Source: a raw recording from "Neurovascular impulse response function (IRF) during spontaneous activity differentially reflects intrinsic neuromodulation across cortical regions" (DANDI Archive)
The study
The authors image the dorsal cortex of awake, head-fixed mice through a wide-field microscope during spontaneous activity, and ask whether the coupling between neuronal activity and blood vessels depends on neuromodulation and arousal, and differs across cortical regions.

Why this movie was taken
It is one of many resting recordings, not chosen for what it shows; no stimulus is given. The male Thy1-jRGECO1a mouse also carries a GRAB acetylcholine sensor. Four simultaneous panels show one hemisphere (front up, midline at right), brighter meaning more; left to right: neuronal calcium (jRGECO1a), acetylcholine (GRAB-ACh), total hemoglobin change (blood volume), deoxyhemoglobin change. Single cells are not resolved; in the first two panels vessel outlines or dimming can be artefacts. The clip lasts 28 s, 141 frames about 0.2 s apart, each averaging two 10 Hz frames, lightly smoothed; grey scales differ between panels; black is outside the brain mask. No scale. Pupil diameter, recorded separately, is 0.21-0.23 of eye diameter until about 11 s, peaks near 0.29 at about 12-13 s, dips to 0.24 and returns to 0.28 at about 21-23 s; whisking stays low (0.03-0.10; run maximum 1.00).

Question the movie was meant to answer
How do calcium, acetylcholine and hemoglobin signals vary in space and time during spontaneous activity, and how do they relate to each other and to pupil size?

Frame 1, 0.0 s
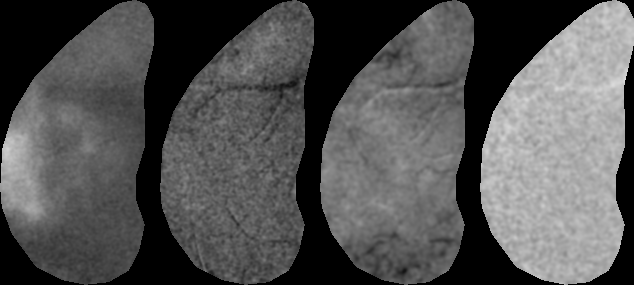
The cortex here is awake and running on its own activity. Thy1-labelled excitatory neurons report calcium through jRGECO1a, a pooled signal from many cell bodies and processes. Cholinergic axons, mostly from the basal forebrain, release the acetylcholine that GRAB-ACh detects and that usually rises with arousal. In other work, local activity dilates arterioles within about a second or two: blood volume rises, and inflow outpacing oxygen use washes out deoxyhemoglobin. The recording asks how firmly these steps stay linked across regions and arousal levels.

At this moment the mouse is quiet, with a small pupil and little whisking. Neurons along the lateral margin, probably lateral somatosensory to auditory cortex, are strongly active, with weaker patches just medial, probably in somatosensory cortex, while medial and posterior cortex is quieter. Acetylcholine shows no matching lateral hotspot; it is low and fairly even, slightly higher frontally, and its dark branching lines are probably vessel artefacts. Blood volume is lower in anterolateral and posterior patches and does not mirror the calcium pattern, as expected if vessels still reflect earlier activity, though weak coupling could look the same. Deoxyhemoglobin is nearly uniform and bright on its scale, so no local washout is evident yet.

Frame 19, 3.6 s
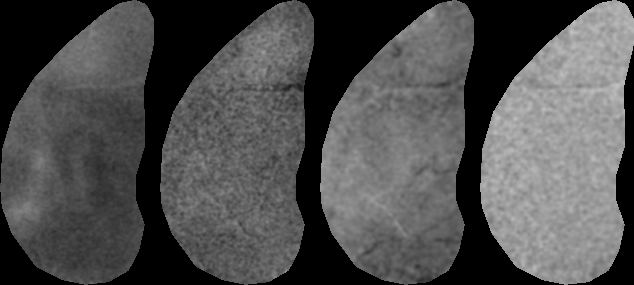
Excitatory activity alternates between lateral and medial cortex rather than staying lateral. The Thy1 neurons' calcium signal is strong along the lateral margin at 0, about 1.2-1.4 and 2.8-3.0 s. In the lull between, at 2.0-2.2 s, neurons fire together from probable anterior somatosensory cortex to the midline and, more weakly, posteriorly, while the lateral margin is quiet. Each lateral return recruits much the same territory with a varying shape. This fits recurrent excitation synchronising local networks and then subsiding, as in quiet wakefulness, though drowsiness could look similar.

Acetylcholine is somewhat higher at 1.6-2.4 s, around the medial event, without a pupil change. Much of its variation repeats about every 0.8 s in step with blood volume, so pulsation or motion probably contributes alongside any release.

Blood volume does not follow each lateral burst. The low posterior patch partly refills by 3.2 s, about a second after posterior neurons brightened, so a weak local response is possible, then dips again. Deoxyhemoglobin drops slightly and evenly, with no focal lateral washout.

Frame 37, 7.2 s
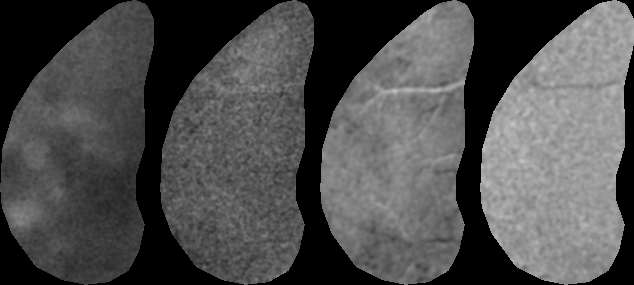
The excitatory network is shifting which areas fire together. Lateral neurons are active around 4.2 s with a separate patch in probable anterior somatosensory cortex; that patch fades by 4.8 s while lateral calcium persists, then both fall quiet at 5.4 s. Activity returns at 6.0 s and by 6.2 s becomes a medial event reaching the midline and posterior cortex. It gives way at 6.8 s to lateral and anterior foci, which break into smaller patches by 7.2 s. Recurrent excitation along shared corticocortical or thalamic pathways could do this, with the recruited areas varying each time.

Acetylcholine brightens at 6.0-6.2 s, most where the medial event is, then drops by 6.6 s. A shared cholinergic pulse is possible, but its map resembles that of calcium, so crosstalk could add to it, and the pupil stays small.

Posterior blood volume falls around 4.2-5.0 s and again by 6.2 s. It recovers by 6.8-7.0 s, some 0.6-0.8 s after posterior neurons fired, so local dilation may add to slow vasomotion. The frontal vessel outline flips too fast for dilation, suggesting brain movement. Deoxyhemoglobin shows no focal washout.

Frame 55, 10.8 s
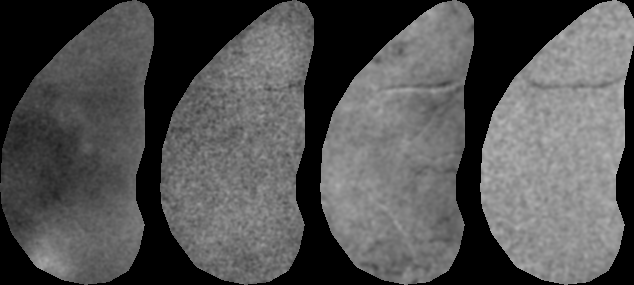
Excitatory activity now alternates between medial and lateral cortex. At 7.8 s, Thy1 neurons fire together from probable somatosensory cortex to the midline and posteriorly, while much of the lateral territory is quiet. That event is gone by 8.4 s. Lateral neurons then build up from 8.8 s to a strong posterolateral burst at 10.2 s, with a brief separate posteromedial patch at 9.6 s. By 10.8 s they are silent and activity remains at the posterior edge. Competing networks or a shared inhibitory lull could explain this.

Acetylcholine rises with the medial event, but also at 8.2 and 9.0 s without one, and is lowest at 10.0-10.2 s, during the lateral burst. Cholinergic tone may favour the medial state, though crosstalk and the rhythmic swings it shares with blood volume weaken the match.

Posterior blood volume dips at 7.8 s, then refills by 8.4-9.0 s, within about a second of the posterior firing. Blood volume rises slightly everywhere then as deoxyhemoglobin falls evenly, compatible with delayed, widespread washout that reverses by 10.2 s. After the repeated lateral firing, blood volume becomes slightly higher laterally than medially from about 10.0 s, a possible weak lateral response.

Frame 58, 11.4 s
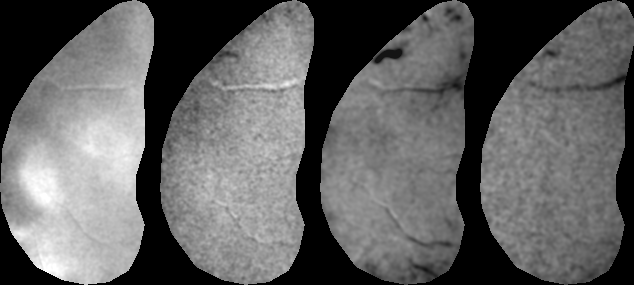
The cortex switches abruptly from local, alternating bursts to firing across the whole hemisphere, probably at the start of a brief arousal. Thy1 neurons are still mostly quiet at 11.0 s. By 11.2 s their calcium rises broadly, first in medial, probably somatosensory, cortex, and by 11.4 s nearly everywhere. A strong focus then ignites in lateral cortex, probably barrel or auditory, so medial and lateral areas are now active together. Shared thalamic or ascending drive could recruit them this fast, though movement may add to the uniform part.

Acetylcholine increases mainly at 11.4 s, broadly but less anterolaterally and without a matching lateral focus. Pupil dilation begins around now, supporting widespread cholinergic release. It does not clearly lead the calcium, however, and crosstalk could contribute.

Deoxyhemoglobin drops evenly and blood volume falls slightly within 0.2 s, as vessel outlines sharpen and frontal dark patches appear. That is too fast for dilation and washout, and suggests brain movement; any true vascular response should come later.

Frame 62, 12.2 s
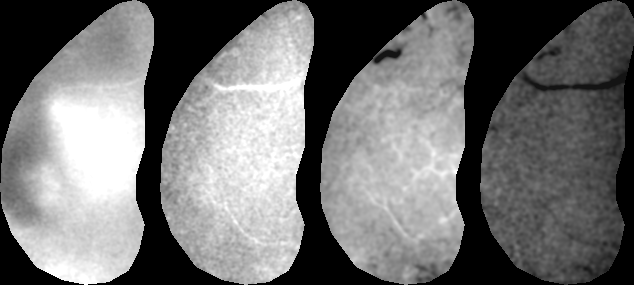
The arousal-linked burst now settles in medial cortex and is followed by the clip's first convincing vascular response. Thy1 neurons in lateral cortex stay strongly active until 11.8 s, while probable anterior somatosensory cortex ignites at 11.6 s. Activity then spreads to the midline, merging into one intense block by 12.2 s as the lateral focus fades and frontal cortex stays weaker. Recurrent or thalamocortical excitation could do this, with inhibition perhaps quieting lateral networks.

Acetylcholine jumps everywhere at 11.6 s, eases, then brightens again by 12.2 s, without sharp borders but most strongly over the medial block and least laterally. With the pupil dilating, widespread cholinergic release is likely; the medial excess could be local release or calcium crosstalk, and residual hemoglobin absorption may add.

From 11.8 s blood volume climbs, and a branching network near the midline, inside the active block, fills progressively: probably pial arterioles dilating, under a second after calcium rose. Deoxyhemoglobin falls across the whole hemisphere, compatible with inflow exceeding oxygen use, but its early, even drop may be partly movement.

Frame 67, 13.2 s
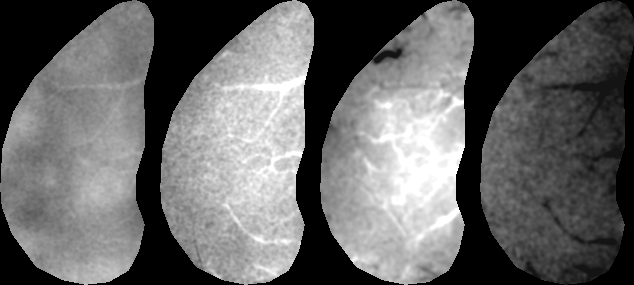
The medial cortex is now delivering the delayed blood-flow response while its burst winds down. Thy1 neurons ease from their intense block by 12.4 s but hold fairly strong medial activity, with a posteromedial focus, until 13.0 s; calcium then drops abruptly by 13.2 s, leaving only weak posteromedial activity, probably as inhibition and adaptation end recurrent firing. Blood volume keeps climbing: branching vessels, probably pial arterioles, fill first, then the tissue between them, suggesting smaller vessels fill downstream. This filling largely matches the earlier medial block. Lateral cortex, active until 11.8 s, gains a little by 12.2 s and then loses it again, perhaps because its burst was shorter, its coupling differs or flow is diverted medially.

Deoxyhemoglobin darkens toward the midline and in branching vessels, probably veins receiving better-oxygenated blood; its deep drop at 12.6 s is too brief to be physiological.

Acetylcholine stays broadly high, strongest around 12.6-12.8 s near the pupil peak, then eases. Its newly bright vessel lines match those low-deoxyhemoglobin vessels, so they are residual absorption rather than release.

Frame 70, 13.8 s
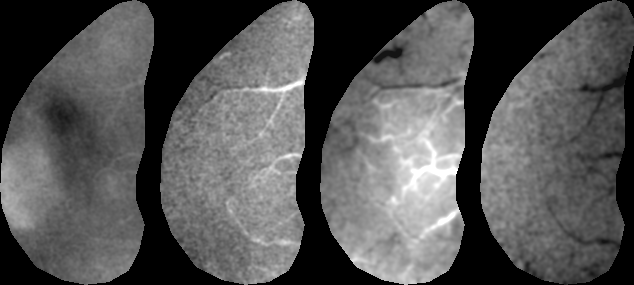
The cortex is leaving its brief arousal: excitation returns to the lateral margin while the somatosensory band falls silent. Thy1 neurons brighten in anterolateral cortex at 13.4 s, fade by 13.6 s, then fire as a broader posterolateral patch by 13.8 s, perhaps a spreading event or two separate ones. Probable somatosensory cortex dims progressively, deepest anteriorly near the 11.6 s ignition site, and the last posteromedial activity fades by 13.8 s. Synaptic depression, adaptation or inhibition could cause this rebound silence; absorption is a weaker explanation, since blood volume is not highest there.

Acetylcholine falls overall, despite a partial rebound at 13.6 s, consistent with release waning after the pupil peak, though some of the drop may be artefact.

Blood volume recedes, anteriorly and between vessels first, leaving branching vessels near the midline still full. Deoxyhemoglobin recovers across the tissue while probable veins stay low near the midline, as if washout is ending but better-oxygenated blood still drains. The new lateral burst has no local blood-volume rise yet.

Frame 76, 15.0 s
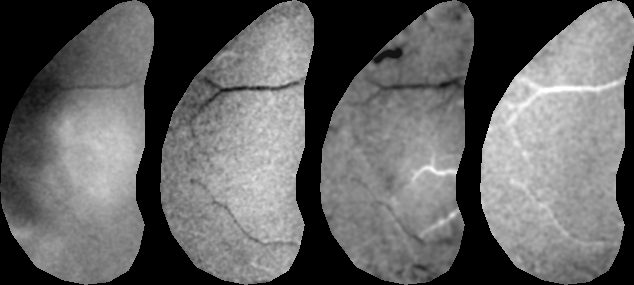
Excitation swings back from lateral to medial cortex while the medial vascular response unwinds and a lateral one probably begins. Thy1 neurons fire posterolaterally at 14.0 s, then at the lateral margin at 14.4 s, and by 14.6 s fall silent across most lateral cortex, apart from a short-lived lateral patch at 14.8 s. The quiet zone has grown from its anterior somatosensory start into areas that just burst, as adaptation or inhibition might produce. Medial neurons, quiet at 14.2 s, brighten by 14.8 s and fire as a broad block by 15.0 s, perhaps released from refractoriness.

Acetylcholine dips at 14.4 s, then rises broadly by 15.0 s, strongest over the medial block; shared drive could explain this, with crosstalk sharpening the match.

Medial blood volume drains until mainly two vessel trunks stay full, probably as arterioles regain tone. Lateral blood volume, falling until 14.6 s, turns upward by 15.0 s while frontal and posterior cortex gain nothing, about a second after the 13.8-14.0 s lateral firing: a plausible local hyperemia. Deoxyhemoglobin climbs almost everywhere, and the anterior vein loses its oxygen-rich blood from its lateral branches toward the midline, the expected drainage direction. Its inverted outline in the acetylcholine signal confirms residual absorption.

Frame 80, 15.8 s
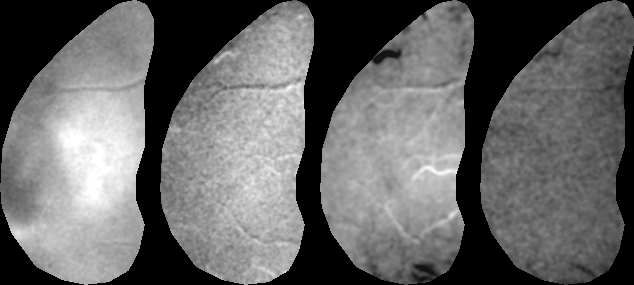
Recurrent or thalamocortical excitation now builds the medial event into the strongest burst since the arousal, while blood flow rises first in the lateral cortex that fired before it. Thy1 neurons hold a moderate block until 15.4 s, when an anterior focus in probable somatosensory cortex stands out; calcium then rises across the block at 15.6 s and peaks as two merged foci by 15.8 s. Lateral cortex stays quieter but partly recovers, with a small posterolateral edge focus persisting.

Acetylcholine rises with this growth by 15.8 s, mostly over the block, as local release or calcium crosstalk would both predict.

Lateral and central blood volume gains about 1 uM by 15.2-15.4 s while medial tissue barely changes, about a second after the 14.0-14.4 s lateral bursts, so probably lateral hyperemia; medial blood volume follows from 15.6 s, within a second of the block reaching full extent. At 15.2 s deoxyhemoglobin is lower laterally than at 14.6 s but higher medially, in keeping with that order, then falls broadly. The anterior vein loses its contrast within 0.2 s at 15.8 s; oxygen-rich blood arriving would do this, although so fast a change may include movement.

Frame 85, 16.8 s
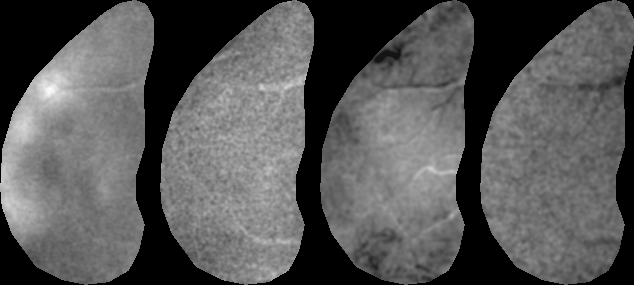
Recurrent firing in the medial block collapses, and excitation swings back to the lateral margin while blood flow stays raised where the burst was. The Thy1 neurons' strongest activity shifts posteromedially by 16.0 s; most of the block drops by 16.2 s, leaving a small focus that fades after 16.4 s. Anterolateral neurons then ignite at 16.4 s, and by 16.8 s much of the lateral margin joins in, including territory that had been quiet. Probable somatosensory cortex behind and medial to them dims, again suggesting post-burst inhibition or adaptation.

Acetylcholine rises broadly at 16.0 s, stays high as calcium collapses, then declines, consistent with diffuse release or slower sensor decay, though absorption may add.

Blood volume falls laterally, frontally and posteriorly but remains higher medially, so the lateral gain around 15.4 s was brief while the medial excess outlasts its burst. Deoxyhemoglobin dips at 16.0-16.2 s, then recovers. The anterior vein, bright until 15.6 s and level with tissue at 15.8 s, is now darker than tissue, most at its medial end, and stays so: a lasting reversal, consistent with well-oxygenated blood from the new hyperemia reaching it.

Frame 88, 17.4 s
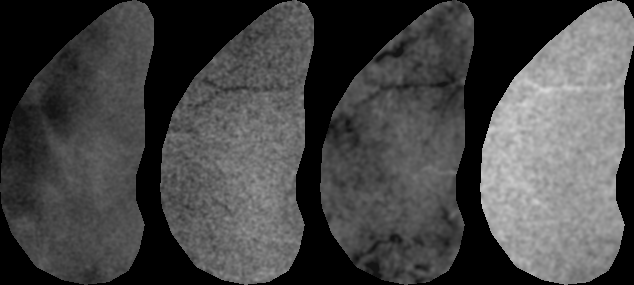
The excitatory network falls into a hemisphere-wide lull as blood flow unwinds past its starting level. Thy1 neurons go quiet along the lateral margin from front to back: the anterolateral focus fades by 17.0 s while posterior lateral neurons stay bright, and only a small posterolateral focus remains at 17.2 s. A frontal patch, probably in motor cortex, fires briefly at 17.2 s. By 17.4 s lateral cortex, just active, joins anterior somatosensory cortex in the deepest silence, again consistent with post-burst inhibition or adaptation. The sharp-edged quiet zones do not match the even hemoglobin change, so absorption alone cannot explain them.

Acetylcholine declines broadly, most anterolaterally, probably as release wanes, though absorption contributes: its anterior vessel line darkens just as deoxyhemoglobin there rises.

Blood volume falls everywhere, to about 2 uM below baseline by 17.4 s, well under its level before the arousal. This resembles the undershoot that follows evoked hyperemia in this kind of preparation (PMC11177117), probably arterioles constricting beyond resting tone, and it would mask any small response to the latest lateral burst. Deoxyhemoglobin climbs everywhere, as ending washout predicts, but so fast and evenly that movement may add.

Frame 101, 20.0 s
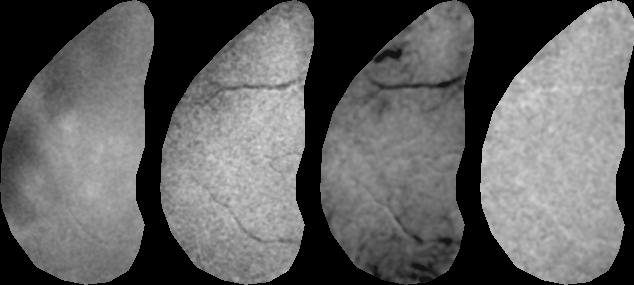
The cortex passes from low acetylcholine with local bursts to a new medial activation with a jump in acetylcholine. Thy1 neurons in probable anterior somatosensory cortex are deeply silent at 17.8 s while probable motor cortex becomes active. Lateral neurons fire by 18.2 s, as a focus at 18.8 s, then strongly across the whole lateral territory at 19.4 s, shrinking to an anterolateral focus at 19.6 s. By 20.0 s lateral firing collapses and a broad medial block takes over, including posterior cortex.

Acetylcholine stays low through these bursts, then jumps by about 2% everywhere within 0.2 s at 20.0 s, even in frontal and lateral cortex where calcium does not rise. Crosstalk therefore cannot explain all of it; a diffuse cholinergic pulse or movement (vessel outlines sharpen in blood volume) could. The pupil is still only about 0.24.

Deoxyhemoglobin peaks near 18.2-18.4 s, brightest in the probable veins, so the rise at 17.4 s was probably partly real. It then falls as blood volume recovers from its undershoot by 18.6 s over frontal, lateral and medial cortex together, slightly more frontally; posterior cortex stays low. The near-simultaneous recovery argues for a shared vascular drive more than local coupling.

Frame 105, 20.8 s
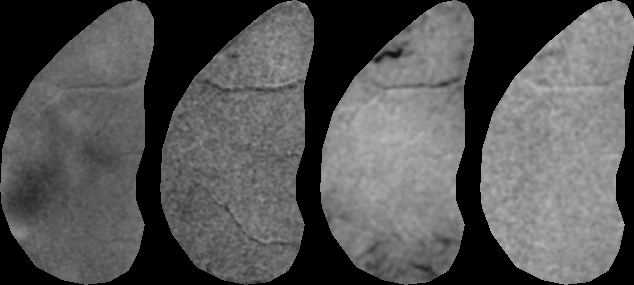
The medial activation breaks into local foci and collapses within 0.8 s, while blood volume rises behind it. Thy1 neurons concentrate their firing in probable anterior somatosensory cortex at 20.2 s, then in a curved band with a separate lateral patch at 20.4 s. Both fade by 20.6 s, and part of the band's territory is among the quietest by 20.8 s, as adaptation or inhibition could produce. Posterolateral cortex also stays silent, except for a small focus at its edge.

Acetylcholine drops by 20.4 s, when these foci are sharpest, rebounds briefly at 20.6 s as they fade, and is low by 20.8 s. Calcium crosstalk cannot explain that mismatch; short release pulses ahead of the pupil's next rise could, although motion or absorption may contribute.

Blood volume climbs first in lateral and central cortex, by 20.2-20.4 s, too soon to answer the medial block alone but about a second after the strong 19.4 s lateral burst, so probably local lateral hyperemia. By 20.6-20.8 s medial cortex joins it, a second response overlapping the first. Posterior cortex also rises but remains lowest. Deoxyhemoglobin falls modestly from 20.6 s, consistent with early washout.

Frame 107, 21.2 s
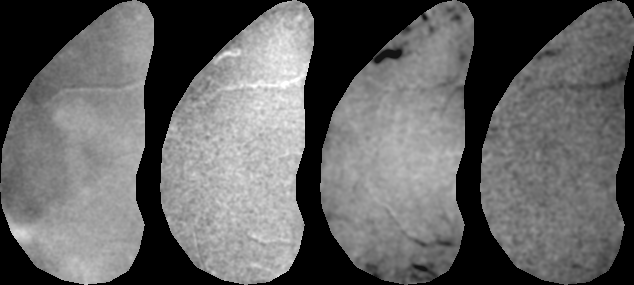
A second brief arousal probably takes hold here, switching the cortex back into its medial state with widespread acetylcholine. By 21.0 s Thy1 neurons brighten from the midline to posterior cortex, and by 21.2 s probable anterior somatosensory cortex, among the quietest areas 0.4 s earlier, forms a distinct patch. Its silence was therefore short-lived, as brief inhibition would allow. Lateral cortex stays comparatively quiet, apart from a strengthening posterolateral edge focus.

Acetylcholine climbs everywhere in two steps, somewhat more medially at 21.0 s and then equally in frontal and medial cortex by 21.2 s, least laterally. With the pupil nearing its second peak, widespread basal forebrain release is likely, and fits that dilation better than the pulse at 20.0 s; crosstalk could add to the medial part.

Deoxyhemoglobin falls evenly and the anterior vein darkens while blood volume, already raised from the preceding activity, barely changes. Washout from that earlier rise would explain this, although so fast a fall may include movement. The vein brightens in both fluorescence signals, so absorption inflates part of their rise; any hyperemia from this activation should come later.

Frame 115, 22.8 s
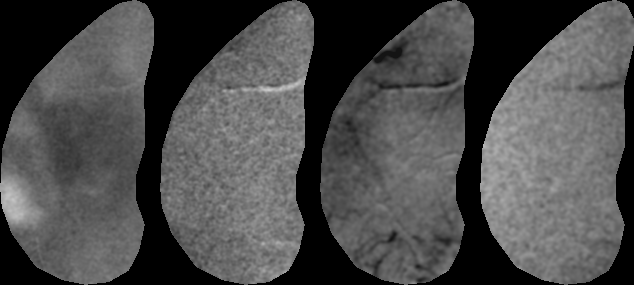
The cortex completes its second arousal-linked burst, then swings back to lateral firing as acetylcholine falls. Thy1 neurons strengthen from the anterior somatosensory patch into a medial block by 21.8-22.0 s while lateral neurons stay quiet. The block dims at 22.2 s as lateral neurons brighten; by 22.4 s the lateral margin and an anterolateral focus dominate, and by 22.8 s a strong posterolateral burst lies beside a silent somatosensory zone, again suggesting post-burst inhibition or adaptation.

Acetylcholine stays fairly high until 22.4 s, outlasting the medial block, then wanes as the posterolateral burst builds. It is again broadly tied to the medial state, with crosstalk or absorption possible.

Blood volume stays modestly raised centrally but, unlike after 12 s, does not surge. From 22.6 s it falls across the hemisphere, most laterally and frontally, leaving only a relative medial excess. Overlapping earlier hyperemia may have limited the response, or vessels may be constricting as they did near 17 s. Deoxyhemoglobin stays low until 22.4 s, then climbs as the anterior vein's lateral part recovers before its medial trunk, consistent with ending washout. Its deepest drop, at 21.8 s, is probably too brief to be physiological.

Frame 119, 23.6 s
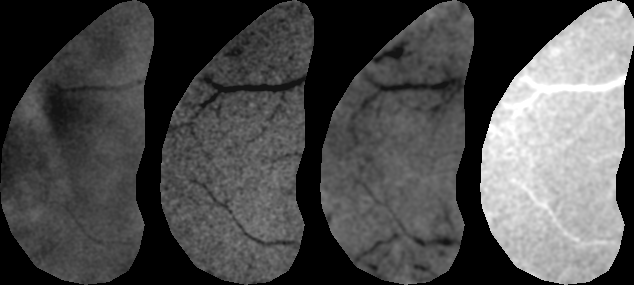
Excitation collapses toward another hemisphere-wide lull after the second medial burst, and venous blood becomes much less oxygenated. Thy1 neurons in the posterolateral burst weaken stepwise, while the territory just anterior falls silent by 23.0-23.2 s and faint bands cross probable somatosensory cortex. By 23.4 s most areas dim. At 23.6 s anterior somatosensory cortex is deeply silent, beside weak anterolateral activity, again fitting post-burst inhibition or adaptation.

Acetylcholine falls broadly, especially frontally, even though the pupil is still near 0.28. Release may wane faster than the pupil constricts, or pupil size and this signal may be only loosely linked here. Its vein lines turn dark as deoxyhemoglobin rises, so absorption deepens the drop.

Deoxyhemoglobin climbs everywhere. The anterior vein changes in its lateral portion and branches before its medial end, then a posterior vein appears, consistent with poorly oxygenated blood draining toward the midline as inflow falls relative to oxygen use. Movement may add to so fast a rise. Blood volume reaches about 2 uM below baseline and loses most of its medial excess, much as at 17.4 s, so no surge followed the 22 s burst, and any lateral response is hidden by this broad fall.

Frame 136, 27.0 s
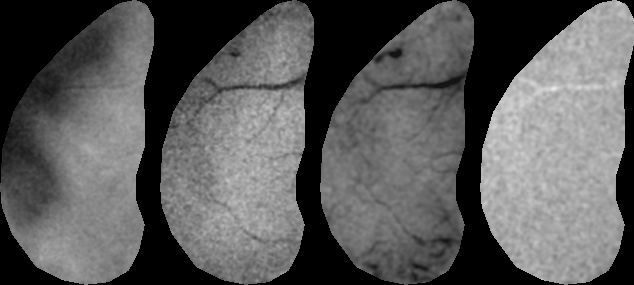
Excitatory networks again alternate between medial and lateral cortex, ending in a broad medial state with a jump in acetylcholine. Thy1 neurons fire as a medial block at 24.0 s, narrowing posteromedially by 24.2 s, while lateral cortex is silent. By 24.8-25.2 s the pattern reverses, with lateral margin, anterolateral and probable motor foci active. The lateral margin is deeply silent by 25.8 s, refires only posterolaterally by 26.4 s, then yields to the medial block by 27.0 s, consistent with adaptation or inhibition.

Acetylcholine stays low through the local bursts, then rises broadly by 27.0 s. The rise is largest medially but nearly as large frontally, where calcium hardly changes, so crosstalk cannot explain it all; diffuse release or movement could. The pupil changes little, at about 0.26-0.27.

Deoxyhemoglobin peaks near 24.0 s, then falls everywhere by 25.0 s as blood volume recovers. That recovery starts across the whole hemisphere at 24.2 s, so it is mostly a shared rebound, ending only slightly higher medially. The 25.0 s lateral burst gains no clear focal hyperemia. By 27.0 s the anterior vessel outline returns in every signal, suggesting movement; the new block's vascular response is still to come.

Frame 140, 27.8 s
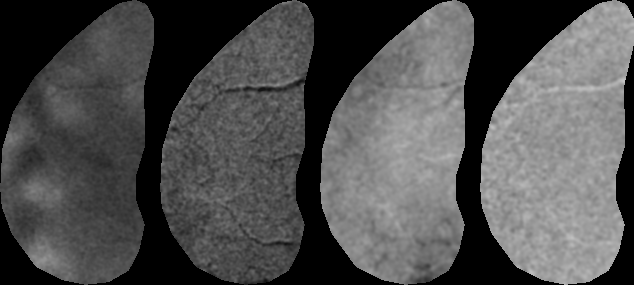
The medial excitatory state winds down and firing breaks into local lateral foci, while blood flow probably begins answering the block. The Thy1 neurons' medial calcium dims stepwise from 27.2 s, as adaptation or inhibition could produce. A posterolateral edge focus outlasts it, strongest around 27.4 s. By 27.8 s separate foci appear in probable anterior somatosensory cortex, at the lateral margin and in posterolateral cortex, with silent gaps between.

Acetylcholine falls broadly alongside the medial calcium and shows none of the new foci clearly. Waning diffuse release would fit, but the parallel decline still allows crosstalk, and the dark vein lines show residual absorption.

Blood volume climbs until 27.6 s, most centrally and medially, within about a second of the medial burst, compatible with arteriolar dilation; paired bright and dark vessel edges and vanishing frontal patches mean movement adds to the early part. Deoxyhemoglobin peaks at 27.2-27.4 s, then falls across the tissue. By 27.8 s the anterior vein has begun to lose its excess too, least at its medial end, consistent with fresher blood reaching the drainage after the tissue. Whether the lateral foci gain hyperemia remains unseen.

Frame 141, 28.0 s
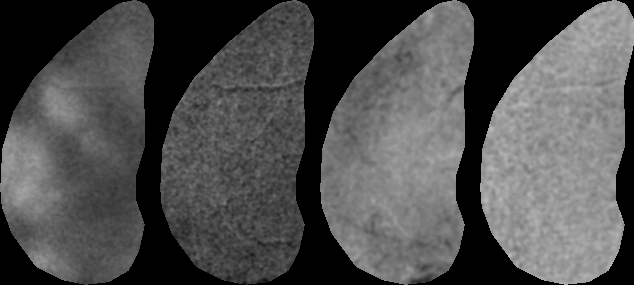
The excitatory network completes another swing from medial to lateral cortex as the clip ends. Within 0.2 s, Thy1 neurons in the lateral and posterolateral foci brighten and fill most of the silent gap between them, forming one broad lateral band. The probable anterior somatosensory focus strengthens too, with a weaker patch posteromedial to it. Local recurrent excitation probably links these neighbouring populations, although shared thalamic input could recruit them together. A quiet zone still separates the band from the somatosensory activity, and medial cortex stays low.

Acetylcholine remains low overall while calcium climbs, so lateral firing again needs no broad cholinergic pulse. The signal does rise by about 0.2% over the lateral band as it falls elsewhere, a faint local match that calcium crosstalk or weak local release could produce.

Blood volume stays highest centrally and medially, over the earlier medial burst, with no lateral hyperemia; it is too early for one. The anterior vein continues to lose its outline in the deoxyhemoglobin and acetylcholine signals, as expected if better-oxygenated blood is now draining, though movement may add to it.

